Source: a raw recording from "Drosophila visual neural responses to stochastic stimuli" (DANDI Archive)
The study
The authors alter ion channel expression in single neuron types of the fruit fly's motion-detection circuit and ask how the timing of these inputs sets the speed tuning of motion detection. Tm3 neurons are excitatory medulla inputs to T4, the direction-selective cells for moving light edges.

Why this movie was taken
It is one of many recordings, from control and manipulated flies, collected to measure the responses of individual cell types to visual stimuli. This living female carries RNAi against the potassium channel slowpoke in Tm3. Two-photon imaging (930 nm) shows Tm3 axons in the optic lobe with GCaMP6f, brighter when calcium rises. One grey panel, fixed contrast, 1 px smoothing, enlarged 2x; scale not recorded, and the picture may be rotated or mirrored. The excerpt covers 0 to 59.69 s (195 frames, each averaging 4 raw frames, about 0.31 s apart); timing assumes 13 Hz, as the file also lists 3 Hz, taken to be an error. What was shown to the fly during the clip is not stored. Stripes or uniform flicker are probably stray stimulus light. Stored frames appear already motion-corrected, so jumps or black margins may occur; bleaching is uncorrected. The clip was not chosen for its content and may be uneventful.

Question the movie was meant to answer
How does calcium in Tm3 axons vary over time during visual stimulation when slowpoke is targeted by RNAi?

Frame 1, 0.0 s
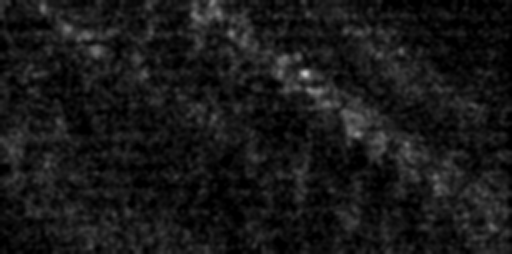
These Tm3 cells are columnar interneurons that cross the fly's medulla and carry news of brightening toward the motion circuit. In other work, L1 is their main input and releases glutamate when its patch of the visual field darkens, and the sign flip that makes Tm3 an ON cell is shared between glutamate-gated chloride channels and GABA receptors at several synapses (PMC6845231). When Tm3 depolarises, calcium enters its arbors and triggers transmitter release, probably acetylcholine, onto T4 dendrites in medulla layer 10. T4 compares these signals with inputs of different timing and sign to extract direction.

Slowpoke is a BK channel, opened jointly by depolarisation and calcium, whose potassium current helps end each response. Knocking it down in Tm3 would probably let voltage and calcium decay more slowly, though a single clip without a control cannot show that.

At this moment the axons hold modest, uneven calcium. GCaMP6f is strongest in a diagonal row of clumps, probably the arbors of neighbouring columns lined up in one layer, with one small varicosity standing out. A fainter parallel band is either another layer or a bundle of axons, and a short row of spots is probably another Tm3 layer or more distant terminals. The close-up shows dim, ill-defined clumps farther along the row. Resting indicator level and weak activity look alike in one noisy frame, so brightness differences between columns may reflect expression or focus as much as calcium.

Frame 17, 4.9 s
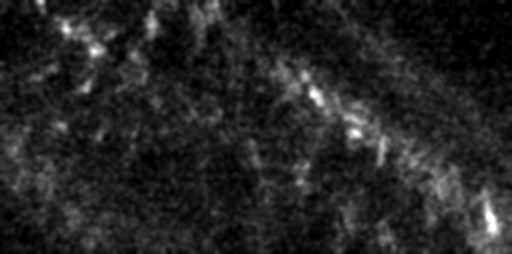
Calcium rises across the Tm3 array at the end of this interval, after about 3.7 s at rest. The rise follows within about 0.3 s of the horizontal stripes vanishing at 3.7 s, so a change in the visual stimulus probably triggered it. The slender process at the far end of the main row leads at 4.0 s, and by 4.3 s the row and the separate terminals have brightened too. By 4.9 s the signal above background has more than doubled in the middle of the row, nearly tripled in its far half and more than tripled in the far-end process, while the near-end arbors gain little. The faint parallel band gains as well, by about half. The unlabelled area outside the arbors does not brighten, so stray light or a uniform gain change cannot explain the rise.

A likely cause is depolarisation of columns whose patch of the visual field brightened, opening voltage-gated calcium channels, most strongly toward the far end. Fine processes also alternate between crisp and blurred from one frame to the next, so small shifts in focal depth add to the picture. But the rise holds through both sharp and blurred frames, which favours calcium. Any effect of slowpoke loss would most likely show in the decay, which has not yet been seen.

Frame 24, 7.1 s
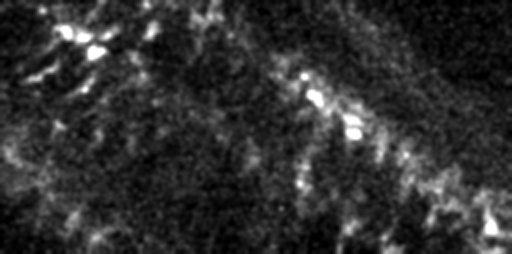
Calcium keeps rising to a first peak in the Tm3 arbors, reaching about three times the resting signal along the middle and far half of the row at 5.8 s and again at 7.1 s. The separate terminals climb too and are brightest at 7.1 s, at about three times rest. The steady high level across the row, the terminals and the arbors in the far corner supports my earlier reading that the 4.9 s brightening was calcium entry. Channels reopening again and again under continuing ON drive would keep calcium high for this long.

The arbors also move through the focal plane, so fine detail is not a clean activity trace. Up to 6.2 s more varicosities and thin neurites stand out, but at 6.5 s most blur and dim together for a frame. In the middle of the row, one varicosity fades just as its neighbour brightens, and both are bright by 7.1 s. Such a swap with loss of fine detail fits a small axial brain movement. A brief shared lapse of drive could contribute, but the 6.5 s dip should not be read as repolarisation and says nothing about slowpoke loss.

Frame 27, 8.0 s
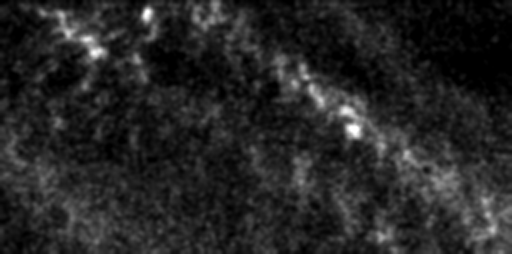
Calcium in the Tm3 arbors stays high but begins to ease from its peak, while the brain shifts repeatedly in focus. Averaged over the middle and far half of the row, the signal drops by about a fifth between 7.1 and 7.4 s and slips slightly further by 8.0 s, remaining more than double its resting level. The separate terminals also give up part of their 7.1 s peak. Averages over whole arbors are less sensitive to focus than single boutons, so some of this easing is probably calcium.

The fine detail follows a different course. Terminals, neurites and varicosities soften at 7.4 s, return sharply at 7.7 s and soften again at 8.0 s. A bouton beside the separate terminals is bright at 7.4 and 8.0 s, but is replaced by its neighbour at 7.1 and 7.7 s. Calcium rising and clearing within Tm3 should change brightness without exchanging which structures are visible, so these swaps are mostly movement. The likely driver is the living fly itself, such as muscle contraction or gut pumping tugging on the brain, though none is visible. The terminals' high signal at 7.1 s may be partly focal for the same reason. One mid-row varicosity stays bright throughout, probably because it extends through both depths or holds more indicator or calcium.

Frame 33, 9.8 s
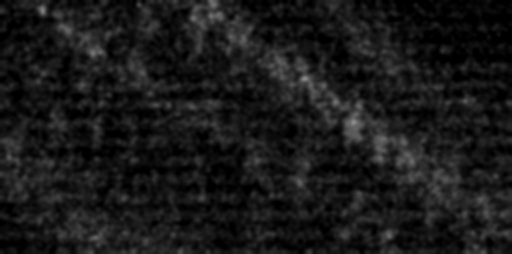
Tm3 calcium falls across the array here, from more than double its resting level to near rest in under 2 s. The row has already lost nearly half of its excess signal by 8.3 s and only partly recovers at 8.6 s, while the arbors are still sharp. The stripes return at 8.9 s, and the decline then continues until the row levels off by about 9.5 s. At 9.5 s much the same varicosities and hooked neurite seen at 8.3 s come back crisp, yet weaker in both the main row and the separate terminals. That near-match in depth makes focus alone a poor explanation. By 9.8 s the arbors have blurred again.

Stray light cannot mimic this drop, because it starts before the stripes and the unlabelled area outside the arbors keeps the same average level. Less ON drive or surround inhibition probably closed voltage-gated channels while pumps cleared calcium. The early start suggests that the drive was already weakening, or that the response was adapting, before the visible stimulus change. Without knowing when the drive ended, the slope cannot be read as a clearance rate, so slowpoke's effect stays untested.

The mid-row varicosity also fades and blurs, which weakens my idea that it spans both depths.

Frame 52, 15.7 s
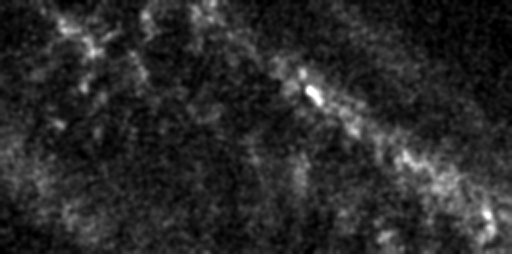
Calcium recovers across the Tm3 array after staying near rest for almost 4 s. At 10.8 and 12.9 s the varicosities and neurites are crisp but weak, which supports the view that the earlier dimming was more than defocus. At 13.8 s, as the stripes disappear, the middle and far parts of the row and the separate terminals all begin to brighten within the same frame. By 14.2 s the middle and far row are well above rest and the far-end process has about doubled. By 15.7 s the row averages more than two and a half times its resting signal, whereas the near-end arbors gain about half as much again. The unlabelled background does not rise with the arbors, so a returning detector baseline cannot explain this.

A changed visual stimulus probably renewed ON drive and reopened calcium channels. GCaMP6f rises within a few hundred milliseconds in other neurons, so a build-up over about 2 s suggests sustained or repeated drive rather than one brief response.

Focus still contributes: between 14.8 and 15.7 s one mid-row varicosity fades while its neighbour becomes the brightest structure. Differences in timing between columns are therefore not a reliable sequence, and slowpoke's effect remains untested.

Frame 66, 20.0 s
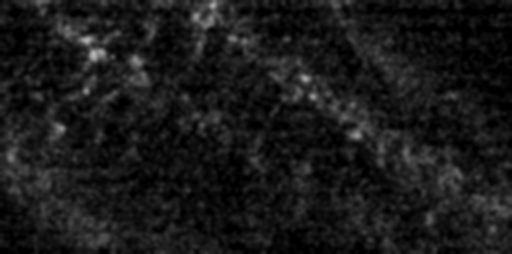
Calcium peaks across the Tm3 array and, after a late rebound, falls a second time. The arbors blur and weaken at 16.3 s, but at 17.2 s nearly the whole main row is bright at about three times rest, now including the near-end arbors that lagged earlier. They are still crisp at 17.8 s and softer by 18.5 s, when the stripes begin to return. At 18.8 s, with the stripes already present, the row is bright and crisp again, close to its 17.2 s peak. Only then does it fall steadily, reaching rest by 20.0 s, a drop that takes about 1.2 s.

The separate terminals lag. They peak at 19.1 s, and at 19.4 s one of them is still very bright although the row's varicosities, in much the same shapes as at 17.8 s, have weakened. Different timing of drive to their columns could explain this, though uneven tilt of the focal plane could contribute.

Since the row is near its peak in a striped frame, the stray light itself does not lower the GCaMP6f signal. The stimulus change probably removed ON drive or recruited surround inhibition, letting pumps clear calcium. The stimulus and focus are not known well enough to turn this fall into a test of slowpoke loss.

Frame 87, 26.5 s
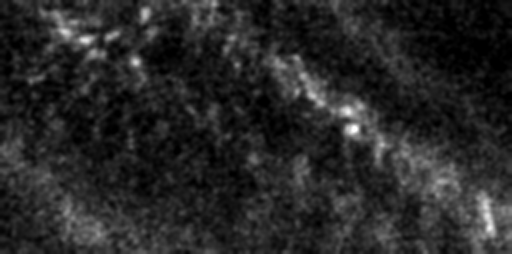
Calcium recovers across much of the Tm3 array again, after staying near rest from 20.0 to 23.4 s. The arbors are weak in that phase even when varicosities are fairly sharp, as at 20.9 and 23.4 s. The stripes are gone at 23.7 s, and by 24.0 s the middle and far half of the row begin to rise. They reach about twice rest at 24.6 s, sag at 24.9 and 25.2 s, then climb to about two and a half times rest by 26.5 s, with the far-end process and separate terminals bright as well. The near-end arbors rise by less than half.

Recoveries near 4, 14 and 24 s and drops near 9 and 19 s suggest a roughly 10 s cycle of about 5 s high and 5 s low. That regularity fits alternating stimulus epochs better than random brain movement. The unlabelled background flickers from frame to frame in the bright epochs but carries steady stripes in the weak ones, so the fly probably sees a changing picture and then a constant screen. In other work, Tm3 gives only a transient response to a constant 5 s brightening (PMC6845231), so a high level lasting 5 s suggests repeated ON drive. Focal shifts still change which neurites show, so the uneven rise says nothing firm about slowpoke loss.

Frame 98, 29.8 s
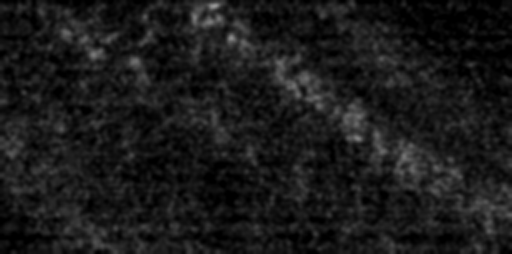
Calcium in the Tm3 array reaches a third peak and then falls abruptly. The arbors blur at 27.1 s, probably from focal movement, but by 28.3 s the mid-row varicosities, separate terminals and far-end process are crisp and bright. At 28.6 s the signal extends along most of the row at over two and a half times rest, even though the stripes have just returned. The fall begins in the next frame: by 28.9 s the row has lost about half its excess, and by 29.2 s about 70 percent. The same isolated bouton and hanging neurites seen at 28.3 s are still recognisable then but much weaker, so defocus alone is a poor explanation. A smaller remainder is still fading at 29.8 s.

A full signal in a striped frame means the stray light does not itself dim the arbors, so clearance after loss of ON drive is the better reading. This drop comes about 10 s after the second, as the proposed cycle predicted. The far-end process loses most of its signal by 29.8 s while the near-end arbors keep more of theirs, which a uniform change would not produce, though tilted focus might.

The bulk of the drop takes about 0.6 s. At one image per 0.3 s, with movement and no control, that cannot reveal an effect of slowpoke loss.

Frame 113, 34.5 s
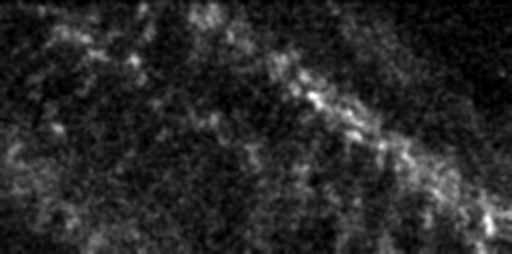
Calcium in the Tm3 array recovers for the fourth time, after nearly 4 s of weak signal. At 32.0 s, varicosities in the middle of the row and the separate terminals are crisp but still dim, so defocus cannot account for the whole low phase. The stripes fade at 33.5 s and mid-row arbors strengthen by 33.8 s. By 34.5 s, the far half of the row and its far-end process have brightened sharply to about three times rest, while near-end arbors and separate terminals gain less, about half as much again.

The timing again fits the roughly 10 s cycle, so renewed ON drive probably reopens calcium channels, most strongly in the columns of the far half. One mid-row varicosity and an isolated bouton stay recognisable from 32.0 to 34.5 s, suggesting similar depth, although the far half also sharpens.

Most of this rise takes about 0.7 s, faster than the build-up over 2 s in the second cycle, so the pace of recovery varies from epoch to epoch, perhaps with what the fly is shown. Fast onset says nothing about slowpoke loss, whose effect would show mainly in decay.

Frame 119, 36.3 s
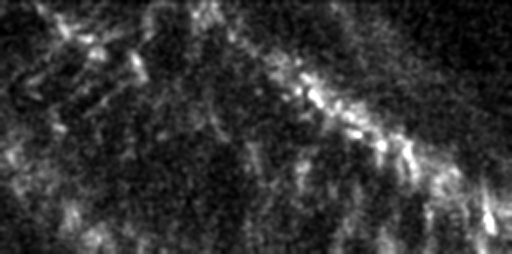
Calcium in the Tm3 array climbs to the highest peak so far, with most of the gain coming late. The arbors blur somewhat at 34.8 and 35.4 s as the brain probably shifts through the focal plane, but are fairly crisp between these dips. From 35.7 to 36.0 s the same varicosities in the middle and far half of the row brighten strongly, along with the separate terminals. By 36.3 s the row carries nearly four times its resting signal and the terminals more than two and a half times theirs. An oblique neurite below the row is clear only at 36.0 s, so depth changed somewhat. Yet the row varicosities remain bright at 36.3 s after that neurite fades, which favours calcium entry over a brief focal match. Near-end arbors this time reach nearly double rest, a real but smaller response, perhaps because their columns receive weaker ON drive or lie less well in focus.

The row sags at 35.1 s even though the arbors are crisp, but it stays about twice rest throughout, so the rise at 34.5 s was real and the drive is probably uneven within the epoch. With the signal still high, this interval offers no decay by which to judge slowpoke loss.

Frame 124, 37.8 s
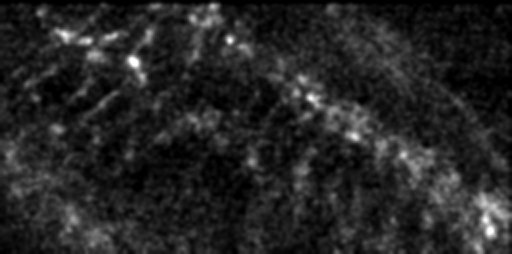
Calcium starts to fall throughout the Tm3 array, with the separate terminals peaking slightly later than the main row. The row is highest at 36.3 to 36.6 s, then declines steadily through 36.9, 37.2 and 37.5 s. The terminals are still brightening at 37.2 s, more than half a second after the row's peak, before they decline too. By 37.8 s both groups have lost about half or more of their excess signal. The isolated bouton, hooked terminal and oblique neurites seen at 36.9 s are again recognisable then, so depth is similar there. Yet the mid-row varicosities are weaker, and one varicosity with its hanging neurite has nearly faded, while the far-end process keeps more of its signal.

Unlike the second and third drops, this decline begins before any stripes, as the first did. Drive to these columns is therefore probably weakening within the epoch, or the response is adapting, and pumps clear calcium as it eases. The terminals' later peak suggests that their columns are driven by another part of the stimulus. The faint parallel band shows a clearer fibre at 37.8 s, so tilted focus may contribute to the differences.

The decline spans more than a second under unknown drive, so it gives no decay rate for slowpoke loss.

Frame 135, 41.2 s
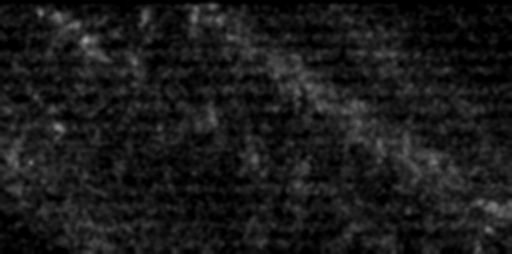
Calcium in the Tm3 array falls for the fourth time, in the separate terminals as well as the main row. At 38.2 to 38.8 s the row recovers to about two and a half times rest, well below its earlier peak, and the terminals remain strong. The dip at 37.8 s was therefore partly focal or brief, on top of a real decline. The stripes return at 38.5 s, but the row is still bright and crisp at 38.8 s. It then loses more than half its excess within one frame, at 39.1 s, and reaches rest by about 40 s. At 39.4 s the hooked terminal, oblique neurites and row varicosities are crisp again in nearly their 37.8 s arrangement, yet much weaker, so defocus alone is a poor explanation.

This drop near 39 s fits the roughly 10 s cycle, and its lag behind the stripes again argues against a stray-light artefact. ON drive was probably withdrawn or inhibition recruited, letting pumps clear calcium. The far-end process keeps visible signal at 39.4 s but is nearly lost by 40.6 s. Slower clearance there is possible, but its partial return at 40.9 s, in a fairly sharp view, points to focal movement too. Without a control, that lag is not evidence of slowpoke loss.

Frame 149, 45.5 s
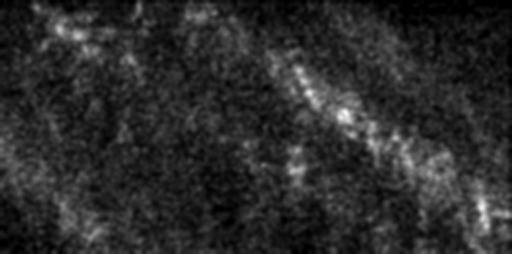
Calcium in the Tm3 array recovers for the fifth time, after a weak phase lasting until 43.4 s. At 41.8 and 42.8 s the row's varicosities and hanging neurites are crisp yet dim, so defocus cannot explain the whole low phase. The stripes are gone at 43.7 s, and by 44.0 s the mid-row arbors and far-end process brighten. The row holds that level for about a second, then rises again to more than twice rest at 45.5 s, when the same mid-row varicosities reappear in nearly their 44.0 s arrangement but stronger. The far-end process and separate terminals have gained too, and the bouton below the row has nearly tripled. This near-match in depth favours continued calcium entry over at least 1.5 s, probably from sustained or repeated ON drive.

The onset falls where the roughly 10 s cycle predicted, further supporting alternating stimulus epochs. Near-end arbors instead fall back to rest after 44.0 s, and a small bouton beneath the separate terminals, visible at 42.8 s and again at 44.3 s, is lost in the blurred view at 45.5 s, so focal movement or tilt still contributes. A rising phase offers no test of slowpoke loss.

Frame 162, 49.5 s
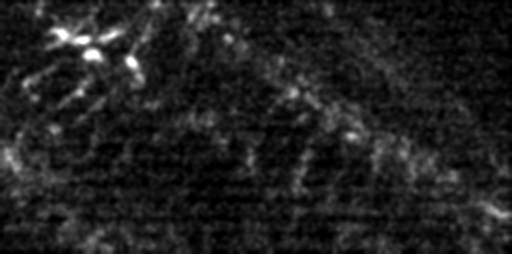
Calcium in the Tm3 array peaks for the fifth time and then splits by location, falling along the main row while surging in the separate terminals. At 45.8 s the row and terminals are bright and crisp, with the row near two and three-quarter times rest. The row stays high through 47.7 s, though blurred at 47.4 s, and is lower by 48.3 s. The stripes return at 48.6 s. From 48.6 to 49.2 s the terminals more than double to their strongest signal of the clip so far, over three times rest, while the row stays about twice rest before falling at 49.5 s. The terminals are already slightly past their peak then.

At 46.8 and 49.5 s the same hooked neurite, oblique neurites and small bouton are crisp, so depth is nearly the same. Between those moments the row varicosities and the isolated bouton below the row weaken, while several terminals gain. Focus or a uniform baseline shift explains this poorly, though tilt could still dim the row.

The surge starts just as the stimulus appears to change, so the terminals' columns may see their patch brighten at that switch and give a brief ON response while the row loses its drive. A similar lag appeared at 19.1 to 19.4 s. Because the terminals gained signal, slow clearance cannot explain them, so they are not evidence of slowpoke loss.

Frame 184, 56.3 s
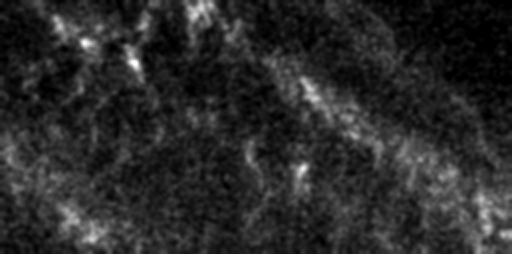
Calcium in the Tm3 array completes its fall and then recovers for the sixth time, with the main row and separate terminals rising together. The row is near rest by 49.8 to 50.2 s, while the terminals fade more gradually from their surge, losing half of their 49.5 s excess by about 50.0 s and nearly all of it by 50.8 s. All arbors then stay weak until 53.5 s. At 53.8 s, with the stripes gone, row and terminals both brighten. At 54.2 s the terminals and oblique neurites appear in nearly their 49.5 s arrangement but dimmer, while the mid-row varicosities are brighter than before. This reversal at similar depth supports the idea that another part of the stimulus drove the terminals at 49.5 s, though tilted focus could contribute.

The row peaks at 54.8 s, sags to below twice rest at 55.1 to 55.4 s and is bright again by 55.7 to 56.3 s, when two terminals, the isolated bouton and a separate arbor cluster beyond the terminals also gain. The fine neurites have changed by then, so focus may add to this late rise.

Recovery near 54 s again fits the 10 s cycle, consistent with renewed ON drive. The terminals' fade is the smoothest drop here, but without a control or a record of their drive it does not test slowpoke loss.

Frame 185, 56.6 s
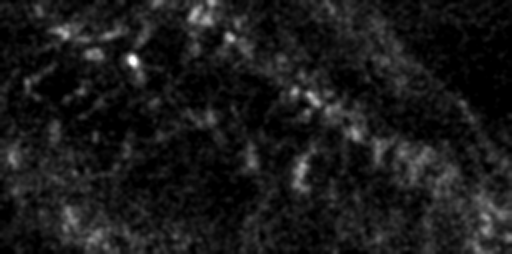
The whole Tm3 array dims within this single 0.3 s step, probably mainly because the brain shifts to another depth. The row, separate terminals, isolated bouton and the arbor cluster beyond the terminals all lose well over half of their excess signal together. That is steeper than any single step in the earlier stimulus-linked falls of the row, and no stripes appear, so calcium clearance alone is an unlikely cause. A brief lapse of ON drive could still contribute.

The picture also sharpens as it dims. The mid-row arbors, a nearly continuous band at 56.3 s, now separate into discrete varicosities, including one at the band's near end that was not distinct before. Among the separate terminals, one rounded bouton dims while a lateral process and thin oblique neurites appear beside it. The winding neurite near the isolated bouton loses its lower stretch as that bouton lengthens. Calcium clearing inside fixed arbors would dim structures without exchanging them like this.

The brightest terminal and several row varicosities remain distinct, and the next drop is not expected until near 59 s. The terminal gain at 56.3 s was therefore probably partly focal, and this dimming says nothing about slowpoke loss.

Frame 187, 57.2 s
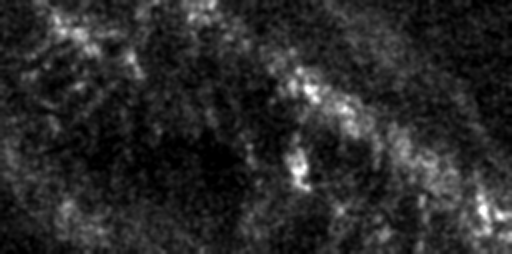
Calcium in the main Tm3 row probably stays high, while the arbors swing through focus once more. From its low at 56.6 s the row's overall signal recovers in two steps, partly at 56.9 s and then to more than twice rest at 57.2 s. The varicosities themselves soften and blur at 56.9 s, then return at 57.2 s brighter than at 56.6 s and merge again into a nearly continuous band, much as at 56.3 s. An array-wide loss and return within 0.9 s, with changing detail and no stripes, fits brain movement better than calcium clearing and re-entering. The row's weakening at 56.6 s was therefore probably mainly focal.

The mid-row varicosity pair keeps its shape as it brightens, and the far-end process also gains, so continued ON drive may be adding calcium there. Meanwhile the brightest separate terminal fades although the terminals as a group recover, and of two processes hanging below the row, one brightens strongly while its neighbour nearly disappears. Such exchanges point to changed depth or tilt, so single-bouton differences here are weak evidence for different drive to row and terminals. The drop expected near 59 s has not begun, leaving no decay to judge slowpoke loss.

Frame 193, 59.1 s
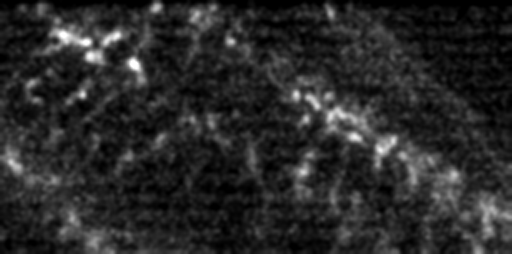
Calcium in the Tm3 array begins to fall in parts of the main row as the separate terminals gain signal. The row as a whole stays more than twice rest through 58.8 s despite repeated focal swings, peaking at 57.8 s, and blurs at 58.8 s as the stripes return. At 59.1 s its varicosities are crisp again, but the near-end arbors and far-end process are weaker. The isolated bouton below the row, strongest at 57.2 to 57.5 s, is clearly dimmer even in this sharp view. The terminals instead become the brightest structures, exceeding their crisp appearances at 57.5 and 58.2 s.

This split resembles those near 19 and 49 s, also just after the stripes return, so the terminals' columns may receive a brief ON drive at that stimulus change. A hooked neurite beside them has appeared, however, so a recurring depth shift or tilt could contribute.

The timing fits the roughly 10 s cycle, and strong arbors in striped frames again show that the stray light itself does not dim them. The mid-row varicosities still hold signal, so clearance is incomplete, and movement and the lack of a control leave slowpoke's effect unresolved.

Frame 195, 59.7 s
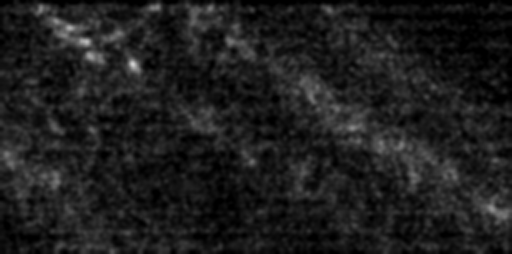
Calcium in the Tm3 array nearly completes its sixth fall, with the separate terminals again lagging the main row, while the brain shifts focus. The row varicosities lose their outlines within one 0.3 s step, leaving a smooth band with one bright mid-row spot at 59.4 s. That abrupt loss of detail is mostly defocus, but the row's overall signal also drops by nearly half of its excess and is close to rest by 59.7 s. The terminals hold almost their full 59.1 s signal at 59.4 s even though they are blurred, then lose about half of their excess by 59.7 s. They again resemble their 59.1 s arrangement there, although the hooked neurite is gone and depth does not match fully.

Because the terminals kept their overall signal through a change of focus, their gain was probably not just a focal match, which supports a brief later drive to their columns.

Drops near 9, 19, 29, 39, 49 and 59 s, each close to the stripes' return, make a roughly 10 s stimulus-locked rhythm the best-supported reading of this clip. The final fall is too blurred and too short to yield a decay rate, and without a control the effect of slowpoke loss remains unknown.

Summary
Tm3 neurons carry news of brightening through the medulla to T4. In other work, L1 is their main input, and the sign flip that makes them ON cells depends on both glutamate-gated chloride channels and GABA receptors (PMC6845231). Depolarisation admits calcium, reported here by GCaMP6f, and drives transmitter release. Slowpoke, a BK channel, normally helps repolarise active cells.

In this clip, Tm3 calcium rose and fell about every 10 s, roughly 5 s high and 5 s low. Recoveries began near 4, 14, 24, 34, 44 and 54 s, each within about 0.3 s of the stripes vanishing. Falls came near 9, 19, 29, 39, 49 and 59 s, around the stripes' return, and most were complete within about 1.5 s. In the first and fourth cycles the decline began before the stripes. The row was sometimes still bright in striped frames, and the unlabelled background kept the same average level, so stray light does not explain the drops. The separate terminals lagged or opposed the row near 19, 49 and 59 s. Throughout, the brain probably moved through focus, exchanging visible neurites within 0.3 s, so single boutons gave no clean calcium trace, though averages over whole arbors showed the cycle clearly.

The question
The movie answers this partly. Under slowpoke RNAi, Tm3 calcium varies in a slow cycle of roughly 10 s that follows apparent stimulus epochs. Signal above background about doubles on average in the middle of the row and nearly triples in its far half, but rises only about 40 percent in the near-end arbors. Weak signal at 0.0 s contrasts with strong signal at 15.7 s and a peak near four times rest at 36.3 s. At 49.2 to 49.5 s the terminals are strong while the row falls. Background flicker in the bright epochs and steady stripes in the weak ones suggest a changing picture alternating with a constant screen, but this is inferred. A control fly in the same dataset alternates with the same period, so the cycle itself is not caused by slowpoke loss. Its falls look similarly quick, but stimulus, depth and movement are not matched between flies and images are 0.3 s apart, so slowpoke's effect on decay remains unanswered.

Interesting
1. Separate terminals outlast or oppose the main row near 19, 49 and 59 s, most clearly when they more than double between 48.6 and 49.2 s. They may belong to columns whose patch of the visual field brightens as the stimulus changes, or to a layer regulated differently. Confidence is moderate that the difference is real, low about its cause, because tilted focus could contribute. Volumetric imaging with a calcium-independent red marker and mapped receptive fields would test this.

2. Near-end arbors gain little in most recoveries, while the middle and far half brighten, as at 45.5 s; at 36.3 s they do respond, but less. Stimulus coverage, surround inhibition or uneven RNAi or indicator expression could explain this. Confidence is moderate that the difference exists, low about its cause. Moving a local bright spot across the columns would separate stimulus position from expression.

3. Most of the row's signal falls within about 0.6 s near 29 s, without an obvious long tail. Other potassium channels may compensate, knockdown may be incomplete, or slowpoke may matter little for slow calcium signals. Confidence is very low, given movement and coarse sampling. Brief flashes in matched controls, with faster motion-corrected imaging, voltage recording and a check of knockdown, would test this.

